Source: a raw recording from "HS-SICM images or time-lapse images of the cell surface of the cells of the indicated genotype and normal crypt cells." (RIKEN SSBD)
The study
The authors use high-speed scanning ion conductance microscopy (HS-SICM), in which a glass nanopipette maps the height of a living cell's surface without contact or labels. They recorded organoid-derived cells from normal mouse intestinal crypts, from mouse intestinal tumours with combinations of driver mutations, and from human colon cancer organoid lines (C3, C14, C45) with or without TGF-β.

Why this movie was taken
It is the one recording of C45 in a collection for comparing surface shape and movement between genotypes and conditions. C45 has no unstimulated recording here. The cells were stimulated with TGF-β, inferred to be before filming; dose, timing and genotype are unknown. Single top-down view; colour is relative height by the usual convention, dark brown low to white high, with no colour bar. 39 frames, listed as 28.8 s apart, about 18 min. Each image is interpolated from about 50 x 50 scan points (inferred). Lateral scale is unknown; the field is probably a membrane patch some micrometres wide. Frames appear individually levelled, so overall rise or fall is lost, and they are not aligned, so whole-pattern shifts may be drift. Straight vertical streaks or steps and single-point specks are probably scan artefacts.

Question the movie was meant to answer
What is the surface topography of TGF-β-stimulated C45 cells, and does it change over minutes, and if so where and how?

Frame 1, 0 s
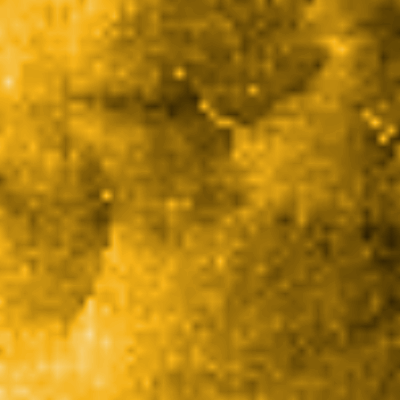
The patch is the upper surface of living C45 human colon cancer cells, a plasma membrane draped over an actin cortex. Actin polymerisation pushes such a surface into ridges, ruffles and microvilli, while myosin contraction and membrane tension flatten or retract them. Each map takes up to 29 s, so only turnover over tens of seconds to minutes can be followed; in osteoblasts, ruffles moving faster than the scan came out distorted (PMC7961864). In many other epithelial cells TGF-β, through SMAD-driven transcription and Rho-family signalling, loosens junctions and rebuilds actin over hours to days; in A549 lung cancer cells RhoA activation, for example, peaks 8 h after stimulation (PMC10821601). C45's genotype is unknown, so it may not respond this way, and without an unstimulated recording no feature can be credited to TGF-β.

At the start the surface is uneven but has no dense carpet of regular microvilli, although coarse sampling could miss fine ones. Broad swells rise along one side, and a raised band separates two low areas. Two relief edges are abrupt: a slanting step where a high sheet drops to a lower surface, and a thin, bent rim bordering a basin. These are probably membrane folds or lamella margins, perhaps one cell lapping over another; a cell–cell border is also possible. Isolated bright points may be short protrusions or scan noise. A single map cannot show movement, so the test is whether these edges advance, retract or dissolve.

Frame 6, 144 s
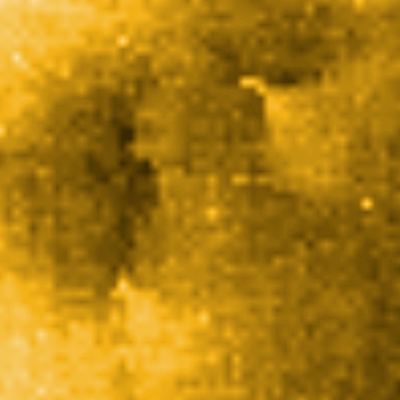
The cell surface keeps its main folds, but their edges move and reshape within two minutes. The slanting step and the bent rim both travel the same way, by roughly 16% and 12% of the field, and most of the pattern shares a shift of this size, so much of this could be drift. Drift alone cannot explain the rest: the step moves somewhat farther than the rim, and the upper basin's margin turns from slanted to nearly level. The low surface beside the step also becomes a deeper, broader hollow relative to its neighbours, mostly after 58 s. Probably the cortex contracts or the membrane sinks there, or the adjoining sheet rises; with each map levelled separately, these cannot be told apart.

The bright point at the step's tip, which I left open as noise, now looks like part of a real thin ridge: it travels with the step's tip from map to map, by about 12% of the field, lengthens into a beaded line by 115 s, then is lost by 144 s. A second beaded line lies across the central band from 86 s. Such ridges may be short-lived actin-supported folds or parts of cell–cell borders.

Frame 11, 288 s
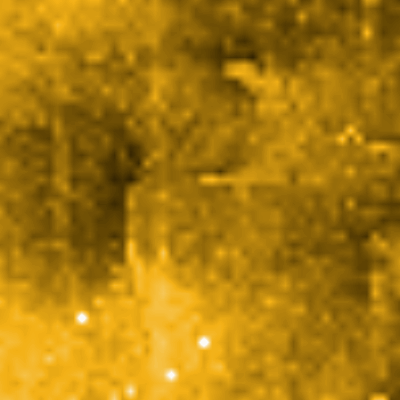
The cells now remodel their folds in opposite ways, one lengthening while another flattens. The crest at the foot of the hollow extends along the hollow's flank, in small steps until 259 s and then sharply by 288 s. Meanwhile the bent rim shifts little, so drift cannot explain it. Probably actin-driven protrusion or a rising neighbouring sheet builds this margin, though the very straight wall at 288 s may be partly scan error. The hollow's bulging side fills in, so its earlier broadening has not continued.

The high sheet behind the rim loses its steep wall, mainly after 202 s, and grades into the central surface. Its cortex may be relaxing, or the floor beside it rising. The rim itself persists as a thicker, oblique fold. Below it, the beaded line of the central band becomes a continuous thin ridge from 202 s onward, and its free end advances by about 5% of the field toward the hollow. Counting its beaded stage, this line has lasted about 200 s, so it could be a stable actin-supported fold or a lamella margin. TGF-β's contribution remains untestable here.

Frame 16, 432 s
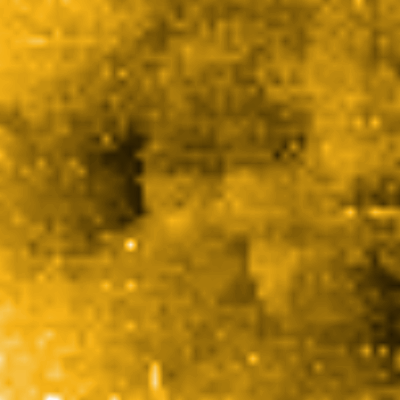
The cells now bring two margins toward each other, the clearest sign yet of active surface movement, because uniform drift cannot carry edges in opposite directions. A raised band appears on the side away from the hollow by 317 s, with low ground already behind it by 345 s. It holds its place and nearly fades at 374 s; by 403 s a broader raised fold stands about 13% of the field nearer the hollow, and by 432 s about 5% nearer still. The hollow's wall moves the other way, by up to a tenth of the field at mid-height but hardly at all at its top; about a third of that may be a shift shared by the whole pattern. The fold is probably an actin-driven ruffle, or a neighbouring cell's margin sliding over. The low ground behind it fits a travelling or re-formed fold better than a spreading sheet.

The crest on the hollow's flank peaks at 317–345 s, then sinks into its surroundings by 432 s, as if its actin support were lost or contraction flattened it. The wall I suspected of scan error persists, so it was largely real. The thin ridge broadens into the edge of a raised sheet above a new trough, favouring a lamella margin. The oblique fold loses its crest by 317 s.

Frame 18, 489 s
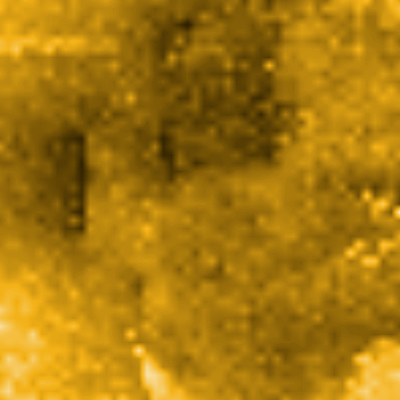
The cells now lose one fold, while other margins advance and new relief rises. The raised sheet that was closing on the hollow is gone by 461 s, along with the trough in front of it. Such a quick loss favours a transient ruffle whose actin support collapsed, and weakens the idea of a lasting lamella or a neighbour's margin.

The hollow's wall reverses, narrowing the hollow as the central surface shifts over it by about a seventh of the field, mostly after 461 s. The upper basin's far wall moves the same way only about half as far, and the ridge near the lower margin barely shifts, so drift may contribute but cannot explain it all. The very straight wall at 489 s may be partly scan error.

That ridge grows from an isolated peak into a tapered fold by 489 s, so the peak was probably real. The mound at the lower corner beyond the lost sheet is larger by 461 s and reaches farther in by 489 s. High ground already showed at that corner at 345–403 s, and the central pattern shifts toward the hollow by about 6% of the field per map, so the mound may simply have been carried into view rather than newly protruded. The upper basin deepens relative to its surroundings.

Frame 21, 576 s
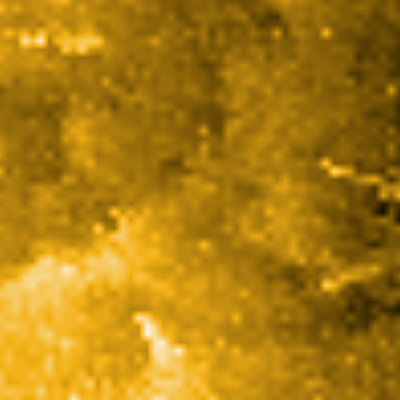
The cells now swap their relief: both depressions become shallow while thin folds sharpen and new high ground forms. The hollow's wall advances a little further by 518 s, then stalls as the hollow fills in relative to its neighbours. The upper basin shallows throughout and shrinks to a narrow groove as its far wall closes in, as if the cortex relaxed or the adjoining sheet spread over it.

Near the lower margin, the beads ahead of the tapered fold join it as one ridge at 576 s, probably by local actin assembly. The raised area beside it gains a crested, slanting edge, mostly after 547 s. The opposite side looks lower in that same map, so levelling may exaggerate this contrast.

Two beaded lines at the side away from the hollow persist and become continuous ridges by 576 s, so they were probably real folds or margins. The corner mound fades by 547 s, favouring a transient bulge, although it may have left the field.

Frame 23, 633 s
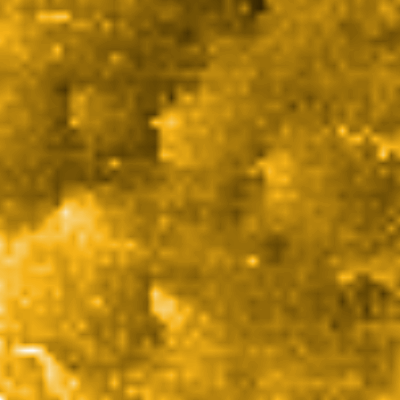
The cells now push a margin across the upper basin's former groove. The faint edge beside the groove probably becomes the tall crest seen by 605 s. It moves about a tenth of the field toward the hollow, then about half as far again by 633 s. Most mapped folds share an upward shift of several percent, so there is drift, but the tapered fold and the ridge on the far side move slightly the opposite way by 633 s. This supports active spreading, probably actin-driven, although a neighbour bulging over remains possible.

A second raised patch appears behind this front by 605 s and persists, so its straight wall was not just scan error. A new bent fold forms near the lower corner by 605 s, too far inside to have drifted in. The tapered fold shortens by 633 s, perhaps losing actin support. The low ground on the far side largely vanishes in one map, strengthening the levelling explanation for that earlier contrast.

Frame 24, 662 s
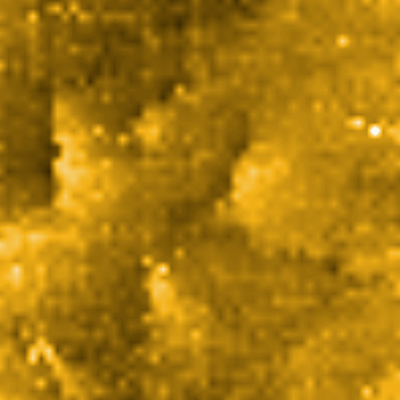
The cells now carry a second margin forward while the front ahead of it loses height, which resembles successive ruffles more than one continuously spreading sheet. The second raised patch broadens, and its edge advances by nearly a tenth of the field in the same direction as the first. The first front moves only about half as far, and its steep crest breaks down into a low mound. The tapered fold barely moves along that axis, so uniform drift cannot explain this. Probably actin assembly renews behind the front as its own support fades. The tapered fold and the far-side ridges do share a smaller shift of a few percent across that axis, probably drift.

Ahead of both fronts, the small raised patch probably grows into a tall wall that joins the high sheet, with newly low ground beyond. New protrusion or a neighbour's margin could build it, but its straightness and separate levelling may exaggerate the step. The bent fold loses most of its flat arm, so it too is being remodelled.

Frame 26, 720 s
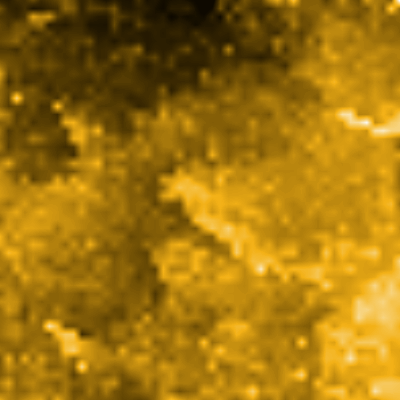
The cells send the second margin forward in a burst while the first front fades, which supports successive ruffles. The second front's leading edge advances by roughly 15% of the field by 691 s, then only a few percent more by 720 s. The first front stalls and flattens, and the tapered fold barely moves, so drift cannot explain the burst.

A beaded ridge forms along the sheet's lower margin by 691 s. By 720 s it and the front make one long oblique crest above a narrow trough, probably an actin-supported ruffle or lamella edge, though an overlapping neighbour could look similar.

Other folds give way. The tall straight wall persists at 691 s, then breaks into a lower, slanting margin set back a few percent, a likely collapse. The tapered fold broadens into a flat patch, and the bent fold straightens into a short ridge. The deep low ground and opposite high corner at 720 s may partly reflect levelling.

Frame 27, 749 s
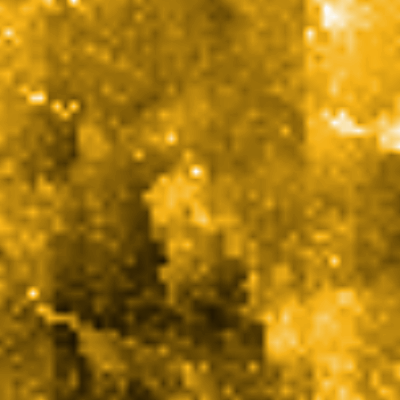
The cells break down the long oblique crest within one frame, consistent with a short-lived ruffle rather than a lasting lamella edge. Its lower half becomes an irregular, stepped margin, while its upper end thickens into a knob. There the trough closes, and the crest merges with the raised patch ahead of it into one tongue. The tongue's outer wall gains only about 3% of the field meanwhile, so the front pauses as it joins the patch, perhaps because its actin support is being rebuilt there; one map cannot show whether it has settled.

The mound at the lower corner now reaches inward by about 14% of the field, too far for the few-percent shift of the far-side ridge, so that high corner was at least partly real. New protrusion or a bulging neighbour could build it, though its straight wall may be partly scan error. The short ridge at the opposite lower corner lengthens into a thin, bent fold.

The deep upper low ground vanishes, supporting levelling as its main cause; the newly dark central floor and abrupt high block carry the same doubt.

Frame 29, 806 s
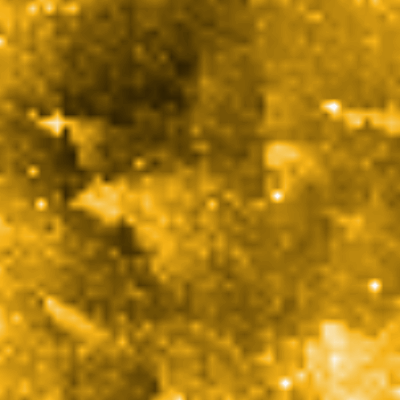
The cells push the tongue forward again, so its front had only paused. Its tip advances in two similar steps, almost a fifth of the field in all, and narrows to a point by 806 s. The tongue's lower flank stays nearly fixed, the ridge near the lower margin barely moves, and the upper ridge shifts slightly the other way, so drift cannot explain it. Probably actin assembly has resumed locally at the tip while the flank is held back, although a neighbour's margin sliding over remains possible.

A tapered fold also rises between the tongue and the far-side ridge by 777 s and draws back into a compact crest by 806 s. The mound at the opposite lower corner withdraws by roughly a tenth of the field, so its inward reach was brief, as a transient bulge would be. The upper beads become a continuous fold by 777 s, and the bent fold straightens into a compact ridge, both probably through local cortical remodelling.

The upper high block and the dark central floor fade, favouring levelling; the new upper low ground carries the same doubt.

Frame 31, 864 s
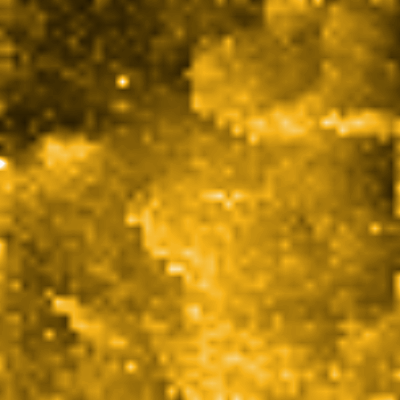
The cells push the tongue out once more and then withdraw it, as expected of a ruffle that loses its actin support. By 835 s its tip has advanced only a few percent of the field, and it looks thicker, blunter and linked to the raised wedge above it. Tongue and wedge end along one straight line, however, so their blunt ends and their link may be partly scan error. By 864 s the narrow part is gone and its margin lies about 17% of the field farther back. The oblique ridge near the lower margin barely moves, so drift cannot explain this; contraction or a sinking membrane could also contribute.

On the far side, a faint step sharpens almost in place into the edge of a rounded, raised lobe. A crest there moves toward the upper fold while that fold shifts slightly the opposite way, and by 864 s they almost form one rim. Local protrusion or a bulging neighbour could build it.

The corner mound fades as ground beside the retreating margin rises, perhaps partly levelling. The upper low ground persists through all three maps, so it was probably partly real.

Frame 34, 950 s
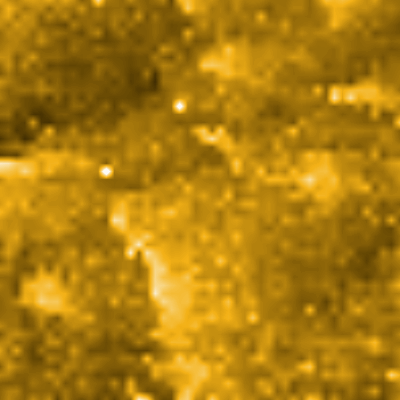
The cells dismantle the rounded lobe: its thick rim is lost by 892 s, leaving only a patch of crest by 950 s. So the near-continuous rim of 864 s was a brief meeting of two folds, probably undone as cortical actin support faded. The upper fold keeps its free end but hooks downward at 892 s, then straightens as it moves outward by about 7% of the field.

Below it, the short bar near the field's centre probably becomes the thin oblique ridge, which moves the same way by over a tenth of the field. The wedge across the low ground shifts slightly the opposite way, so uniform drift is not enough. A new mound rises between fold and ridge by 921 s and persists, probably a local protrusion.

The tongue's margin steepens and regains several percent of the field, but the oblique ridge shifts similarly while condensing into a mound. That recovery may therefore be partly drift rather than renewed protrusion.

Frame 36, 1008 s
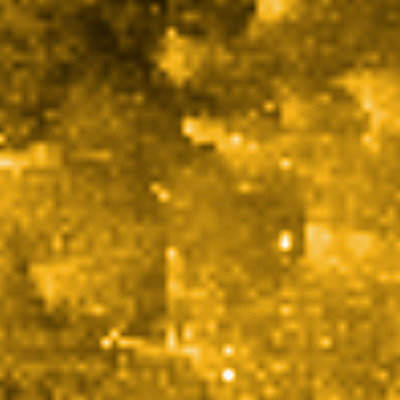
The cells withdraw the tongue's upper part again, so its recovery at 950 s was brief whether or not drift contributed. By 979 s the knob is gone and the margin there lies about 15% of the field farther back, while the lower part retreats only a few percent. The mound beyond the margin barely moves, so drift cannot explain this; probably actin support fails locally and the cortex flattens. The new margin stays put to 1008 s, though its straightness may be partly scan error. At its foot, separate beads join a thin ridge by 1008 s, suggesting a real fold.

The thin oblique ridge thickens into a bar and its free end advances a few percent, probably by renewed actin assembly. The raised patch above it moves the same way by about a tenth of the field, while the upper fold shifts slightly oppositely and bends downward.

On the far side the mound disperses, and a tall block rises below it by 1008 s: new protrusion or displaced relief, its straight wall doubtful.

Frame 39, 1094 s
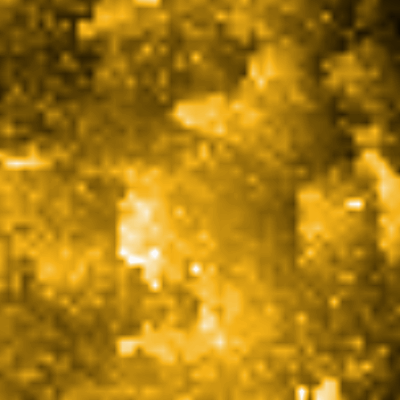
The cells push the tongue out once more as this recording ends. Its lower part first retreats by almost a tenth of the field up to 1065 s. By 1094 s a tall raised patch has formed above it, with a margin more than a tenth of the field farther out. A thin straight line near that place at 1065 s may be its first edge or only a scan streak, and no later map tests whether the patch lasts. The ridge at its foot thickens while its tip shifts slightly the opposite way, so drift cannot explain this. Probably actin assembly restarts locally, although a bulging neighbour remains possible.

On the far side the block whose wall I doubted persists, so it was largely real. A crest grows behind it from 1036 s and extends toward the upper fold. That fold breaks up by 1094 s, though levelling may exaggerate the new low ground around it. The bar broadens into a wedge with its free end nearly fixed.

Over 18 minutes these cells repeatedly build and dismantle folds and margins, resembling ruffling, and they do so more strongly later on. Fold-scale relief is about 1.4 times larger in the last third than in the first, and each map resembles the next less (correlation about 0.6 instead of 0.8 after removing the shared shift). More specks appear too, so poorer scanning may contribute. Without an unstimulated recording, TGF-β's role remains unknown.

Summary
C45 cells carry an uneven upper membrane over an actin cortex, which probably raises folds by polymerisation and flattens them by contraction or loss of support. At 0 s the surface has broad swells, a slanting step and a thin bent rim. By 288 s one crest lengthens while the rim's high sheet loses its wall. Between 374 and 432 s a raised fold and the hollow's wall move toward each other, and by 461 s the fold is gone. Around 605 s the cells push a front across the upper basin's former groove, and from then on the relief is steeper. A second front bursts forward by 691 s as the first flattens, then forms a long crest at 720 s that breaks down by 749 s. A tongue at this margin advances to 835 s, withdraws by 864 s, partly recovers at 950 s (perhaps drift), withdraws by 979 s and rises again at 1094 s, in the last map only. Elsewhere, a rounded lobe forms and is dismantled (835–950 s). Neighbouring cells sliding over or bulging remain possible causes.

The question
The movie answers partly. It shows that TGF-β-stimulated C45 cells have folds, sheet edges and raised patches, with no dense microvillar carpet resolved, and that this relief changes within minutes. The change also grows. Once the shared shift is removed, neighbouring maps correlate at about 0.8 up to roughly 6 min and about 0.6 from about 7 min onward, and fold-scale relief is about 1.4 times larger in the last third than in the first. Specks also increase, so poorer scanning may account for part of this. The pattern as a whole creeps one way by at least a third of the field, which could be drift or movement of the cells. Change beyond that is local, at margins and ridges: opposed movements at 374–432 s, the second front at 662–720 s, and the tongue at 777–864 s and 1094 s, all beside features that stay put or move otherwise, so uniform drift is insufficient. Broad highs and lows, as at 633 and 749 s, and very straight walls may be levelling or scan error. True heights, speeds in micrometres and which cell owns each fold are unknown. TGF-β's effect cannot be judged without unstimulated C45.

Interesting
1. The cells repeatedly extend and withdraw one margin (777–1094 s). In A431 cells, Rac activity accompanies local protrusion and Rho activity the retraction that follows (PMC10724141); a similar cycle could act here. I am fairly sure of the withdrawals at 864 and 979 s but not of any rhythm. Test with longer recordings, fiducial beads, an actin reporter and Arp2/3 inhibition, with and without TGF-β.

2. A second front rises behind a fading first (605–720 s), as travelling actin waves might do. In fibroblasts, circular dorsal ruffles reappear at one place, typically every 5–6 minutes, and behave like waves in an active medium (PMC4289068). Confidence is moderate, since a neighbour sliding over could look similar. Test by imaging actin and a Rac sensor with HS-SICM, in mosaically labelled cells that reveal the borders.

3. Beaded lines become continuous ridges (86–202, 547–576, 777 and 1008 s). Microvilli or short protrusions may merge into folds. Confidence is low, because coarse sampling can make a thin ridge look beaded. Test with finer scans of small areas, and ezrin and actin staining of the same cells.

4. Remodelling and relief both increase during the recording. The cells may be becoming more active, or scanning may disturb them or lose quality. Confidence is low as to cause. Test with repeated scans of fixed cells, and by returning to a patch left unscanned.

